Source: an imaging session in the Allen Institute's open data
# A motor cortex neuron that won without learning

For nineteen minutes, one neuron in a mouse's motor cortex controlled a water spout, and it brought the spout in on 100 of 101 trials. That looks like mastery. Yet the neuron did not respond reliably when a trial began, burst no more often than before the task, and did not improve with practice. The task turned out to be so easy that the flicker of the measurement could have won almost every trial.

The session therefore shows upper motor cortex when its activity decides how soon reward comes, but hardly whether it comes. Some cells marked the start of a trial, others followed the approaching spout or the first eager licks, and most faded once the spout arrived. This pattern largely held while the mouse gradually lost interest. The one cell that mattered for reward gave no sign of being singled out.

## The circuit and the task

Excitatory neurons in layer 2/3 of primary motor cortex receive input from sensory cortex, frontal cortex and thalamus. They excite one another and the deeper neurons that send commands to the brainstem and spinal cord. A brain–computer interface tests how flexible this network is, because the experimenter decides which cell's activity counts as the action.

In a study of this same task, mice usually learned within minutes. The chosen cell's response grew about 2.2-fold by the fortieth trial while most surrounding cells changed little, and brief bursts drove most of the spout's travel (Daie and colleagues, 2026, bioRxiv preprint).

Here, a female mouse almost seven months old sat head-fixed under a two-photon microscope focused about 125 micrometres into the left primary motor cortex. Her excitatory neurons made a calcium indicator that brightens when they fire. Nineteen hand-picked cells were read about ten times a second. One was the conditioned neuron, and I call the other 18 its neighbours. Responses are given as percentages of a cell's baseline brightness. A burst means a rise of more than 60%, averaged over a second.

Each trial began with the spout withdrawing and a sound cue. Whenever the conditioned neuron was brighter than a fixed threshold, the spout stepped forward, faster for a brighter signal. Ten steps, about 6 millimetres, had to be completed within ten seconds. A lick then released water. The next trial could not start until the cell had dropped below threshold. The spout's stepping rate followed this neuron closely (correlation 0.94, against at most 0.33 for any neighbour), with an apparent delay of 0.7 to 1 second.

The numbered findings all come from this one session, leaving out a brief unrewarded opening run under a different rule. Their mechanisms are interpretations.

## 1. The conditioned neuron hardly needed to fire

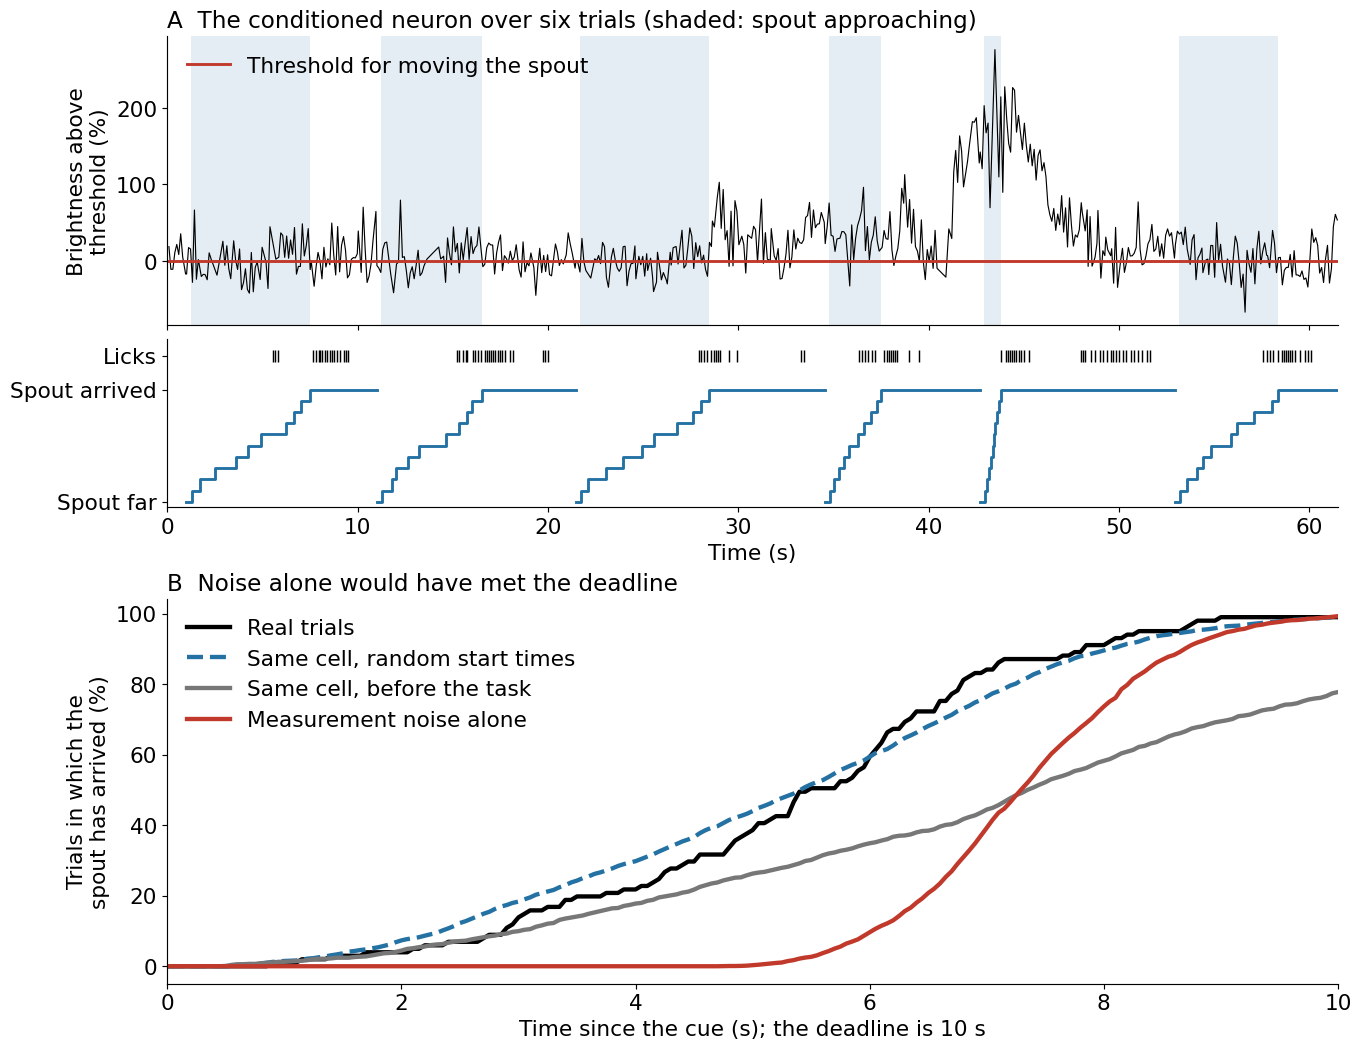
The threshold sat at the cell's median brightness before the task, and single readings jittered by about 19% of that level. Upward jitter advanced the spout, while downward jitter never pulled it back. This made a ratchet. In the first three trials of panel A, the spout climbs steadily although the cell never bursts. In the fifth, a real burst, already under way at the cue, delivers it in under a second.

A model of the spout, fed the cell's signal, predicted arrival times on held-out trials with a typical error of 0.09 seconds. It can therefore say what other signals would have earned. A flat signal at threshold, about where the quiet cell sat during the task, met the deadline on 99% of trials with only the jitter added. The margin was thin, since a level 6% lower won about two trials in three. The real signal with its large excursions cut away succeeded on 98%. Sixteen of the 18 neighbours, given equivalent thresholds, would have scored at least 96%. Averaging the real signal over a second, which removes most jitter and keeps the bursts, cut success to about 55%.

The cell's signal did add speed. Real arrivals took a median of 5.4 seconds, against 7.3 for jitter alone. Its activity during the task also beat its activity beforehand, which would have succeeded on 78% of trials.

That advantage was not special to this cell, however. It was 8% brighter during the task than before, and so was the median cell. Seventeen of the 19 brightened. General arousal could do this, as could a small shift in focus, and either would lift the cell over a fixed threshold.

## 2. The neuron neither answered the cue nor improved

A cell under deliberate control should work hardest when its activity counts. This one rose by only 2% at trial start, within the range of chance. Pretend trials, begun at random moments in its recorded activity, brought the spout in just as fast as real ones: 5.4 seconds for both. The cell burst 31 times during the task, or 1.6 times a minute, against 2.3 times a minute from just eight bursts in the three and a half minutes beforehand.

Performance actually slipped, from a median of 5.0 seconds in the first 30 trials to 6.0 in the last 30. The cell's baseline dimmed by 6% over that span, and with the baseline held steady the modelled slowing roughly halved and was no longer reliable. The dimming could reflect less background firing, but the tissue also drifted by about 4 micrometres over the session. It is not good evidence that the cell learned to be quieter.

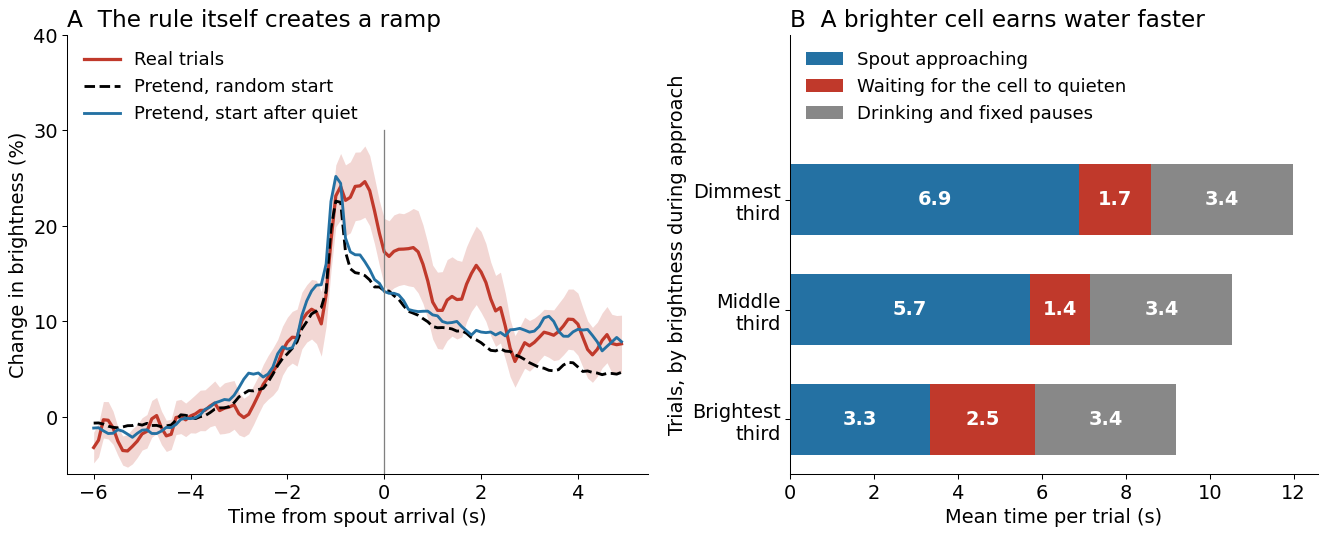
Averaged around spout arrival, the neuron shows a handsome ramp that could pass for a motor command (panel A; shading in the graphs shows the standard error). But trials end when the cell happens to be bright, so any fluctuating signal would ramp. In the last second that could still influence the spout, the rise was 10.4% in real trials and 9.7% in pretend ones.

In the final second before arrival, the real rise was larger, 24% against 16%. That gap narrowed to within chance when pretend trials, like real ones, had to begin after a quiet moment: they then rose by 18%. Given the delay, most of any excess came too late to help. If real, it may be a reaction to the spout the cell had summoned, or part of the preparation to drink.

## 3. Activity brought water faster, though bursts gave time back

The cell's activity did pay. Among the 93 trials in which the mouse drank promptly, the spout arrived in 3.3 seconds on average in the third with the brightest approach, against 6.9 seconds in the dimmest third (panel B above). The full trial cycle shortened from 12.0 to 9.2 seconds, which is about 30% more rewards per minute.

Large bursts carried a cost. In the 15 trials with a burst during the approach, the spout arrived in 3.4 seconds, against 5.7 in the other 78. But a burst outlasts the approach, and the next trial had to wait for the cell to quieten. That wait grew from 1.6 to 3.6 seconds. The cycle lasted 10.3 seconds with a burst and 10.6 without, although so few trials could hide a net gain or loss of two seconds. The cause of the wait is probably the persistence of the signal: firing continues for a while, and calcium and its indicator take further time to recover.

Why, then, did the cell not improve? Reinforcement is generally thought to strengthen activity that is followed by a better outcome than expected. Here activity made water come sooner but barely changed the chance of getting it, and the feedback came later than the half second typical of the published study. That may have been too weak a lesson. The explanation remains a guess. The published mice learned with thresholds set by the same rule, and despite their own lengthening waits between trials. This cell may simply have been difficult to recruit.

## 4. Different neighbours marked the start, the approach and the first licks

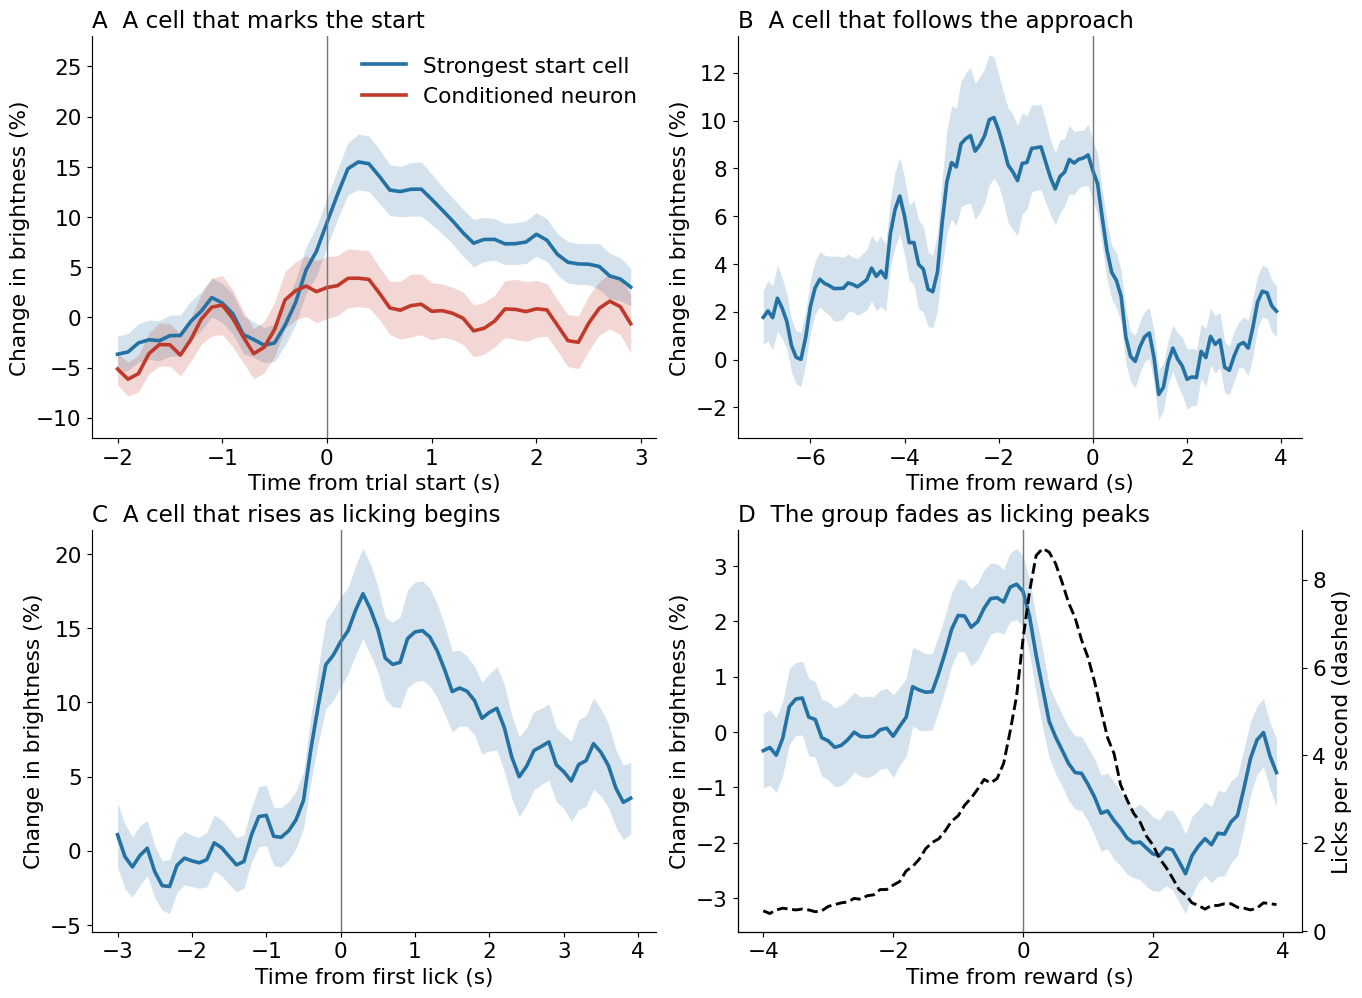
The start of a trial lifted the neighbours together by about 3.6% over the first second, with a peak inside half a second. This was not a rebound from the quiet moment that had to precede each trial, since similar moments at other times were followed by no rise. Six cells responded reliably, and three clearly exceeded the signal shared across the group. They rose by 14%, 9% and 8%. Panel A shows the strongest, whose slight head start is about the size of the timing uncertainty. The sound, the withdrawing spout and any startle all came together, so the trigger is unknown. One of the three never burst, and its response might belong to fibres passing around it.

Four other cells rose by 5% to 11% in the last second of the approach, reliably more than in pretend trials. Two of them make an instructive pair.

The cell in panel B followed the spout. It stayed elevated for about the last three seconds of the approach and fell back within a second of reward. All eight of its bursts occurred while the spout was approaching, a phase that filled 48% of the session. Spout position predicted its activity on held-out trials, and licking added nothing.

The cell in panel C followed the mouse's anticipatory licking. She often began touching the spout with her tongue before it had fully arrived, and this cell rose by 14% around the first contact. It rose by 18% on the 36 trials in which she began more than 1.5 seconds early. Spout arrival brought a 12% rise when she licked in advance, but only 3% when she did not. Later licking bouts at the stationary spout gave a weaker, borderline rise of about 5%.

A cell's response at trial start said little about its response at the first lick (correlation across cells −0.09), although the strongest start cell responded to both. A plausible reading is that these cells sample different inputs, some reporting the moving spout and others the launch of a mouth movement. In the published version of the task, a pole on the spout signals its position to the whiskers. Without video, sensation cannot be separated from small movements made in response.

## 5. The cells faded just as drinking peaked

The most widespread event was a fall. Between the last second before reward and the period one to three seconds after it, 17 of the 19 cells dimmed, 13 of them reliably. The neighbours as a group fell by 4.2%, and did so on 76 of the 99 rewarded trials. Pretend trials gave only 1.3%. Seven cells fell reliably further than in pretend trials, by 4% to 10%, and five fell further than the shared signal could explain.

The decline began while licking was accelerating, from about three licks a second before reward to eight just after (panel D above). These cells were therefore not simply tracking the work of the tongue.

The mouse's late lapses hint at what ended their activity. On seven trials the spout arrived and she ignored it for more than three seconds. The group still fell after arrival on six of them, by 6% on average across the seven. On the six occasions when she eventually drank, the water brought no net fall. These are few trials, and the cells had little left to lose by then. Still, they point to the end of the approach as the cause, more than to the water. The simplest mechanism is that excitatory drive stops when the spout stops. Active inhibition is also possible, and calcium signals from excitatory cells cannot tell the two apart.

Two cells ran the other way, rising by 7% and 4% about a second after reward. The stronger one, which dipped as licking began, was also the cell most sensitive to brain motion, so it is a doubtful reward cell. The scarcity of reward responses fits other work: motor cortex pyramidal neurons responded robustly to a novel reward and then habituated (Lee and colleagues, 2022, eLife).

## 6. The largest events were mostly each cell's own

These task responses were small ripples beside the bursts. Eighteen of the 19 cells burst at least once, giving 326 bursts in all. A typical one lasted 2.1 seconds at half its height, and the largest reached more than four times baseline brightness.

Half of the bursts peaked with no other recorded cell peaking within a second, only a little below the 57% expected of independent cells. No burst had more than four companions. The median correlation between two cells was 0.11 and the highest 0.33, so none appears to be a second view of the same neuron.

Trial start, spout position, licking and reward together predicted at most about 6% of any cell's fluctuations on held-out trials, and essentially none for the median cell. Measurement noise lowers these figures, but the bursts stand far above the noise. They may accompany movements of the paws, face or trunk that went unrecorded. Whatever drove them, the cells had a good deal of independent variation. That is thought to be the raw material for single-neuron conditioning, though here it produced no visible learning.

## 7. The cells kept their roles as the mouse lost interest

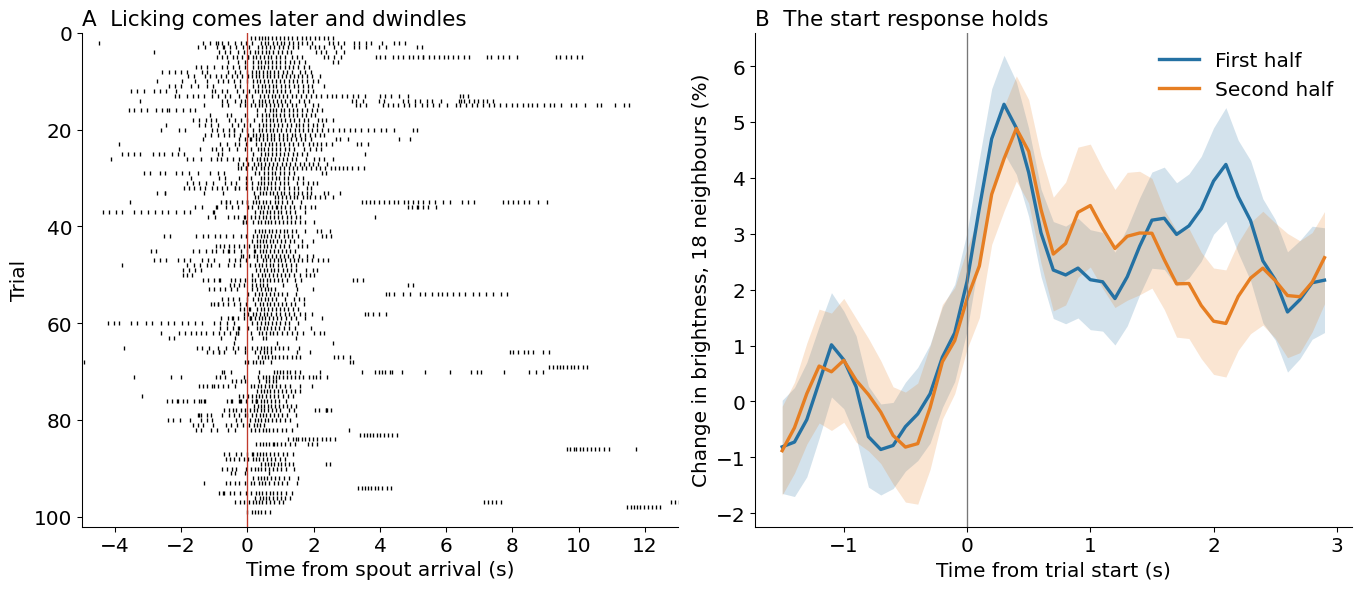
The mouse changed more than her neurons did. She licked in advance of the spout on 19 of the first 20 trials and on only 8 of the last 20. Her licks per trial halved, from a median of about 26 to about 12. All seven long lapses came in the last third of the trials, and one lasted 26 seconds. Satiety is the obvious explanation, though thirst was not measured.

The neighbours' response at trial start did not clearly follow her down. It was 3.5% in the first half of the session and 3.6% in the second, and a dip from 4% in the first 20 trials to 2% in the last 20 was within the noise. The same cells carried it, with a correlation of 0.74 between their early and late response sizes. This persistence suggests a sensory or orienting input that outlasts eagerness to drink.

Whole-trial activity patterns were also about as stable as the noise allowed. For the median cell, the two halves of the session correlated at 0.55, within the range of 0.48 to 0.73 obtained by splitting trials at random. The spout-following cell was the steadiest, at 0.90. Four cells had no repeatable pattern at all. The strongest start cell was a possible exception to the stability: it kept its start response, but its fall after reward shrank from 13% to 3% and its first-lick response doubled.

## How far this reaches

Nineteen selected cells cannot give the proportions of cell types in motor cortex, and learning could have occurred in cells that were not watched. The mouse's training history is not given, though her early anticipatory licking suggests that she knew the routine. The signals include light from surrounding fibres, so the few-percent changes shared by all cells are best read as activity of the local tissue. Slow brain motion accounted for about 3% of a typical cell's variation, and allowing for it left the start response and the fall after reward largely intact. Fast jolts could not be measured, and timing relative to behaviour is uncertain by about 0.3 seconds.

Within those limits, this patch of cortex carried a small but repeatable trace of the trial's course, while the conditioned neuron showed no sign of coming under control. About a hundred rewards, each formally earned by that neuron, did not strengthen it. A near-perfect score, then, need not mean that a circuit has learned. Whether this one would have changed had failure been a real risk is a question one session cannot answer.

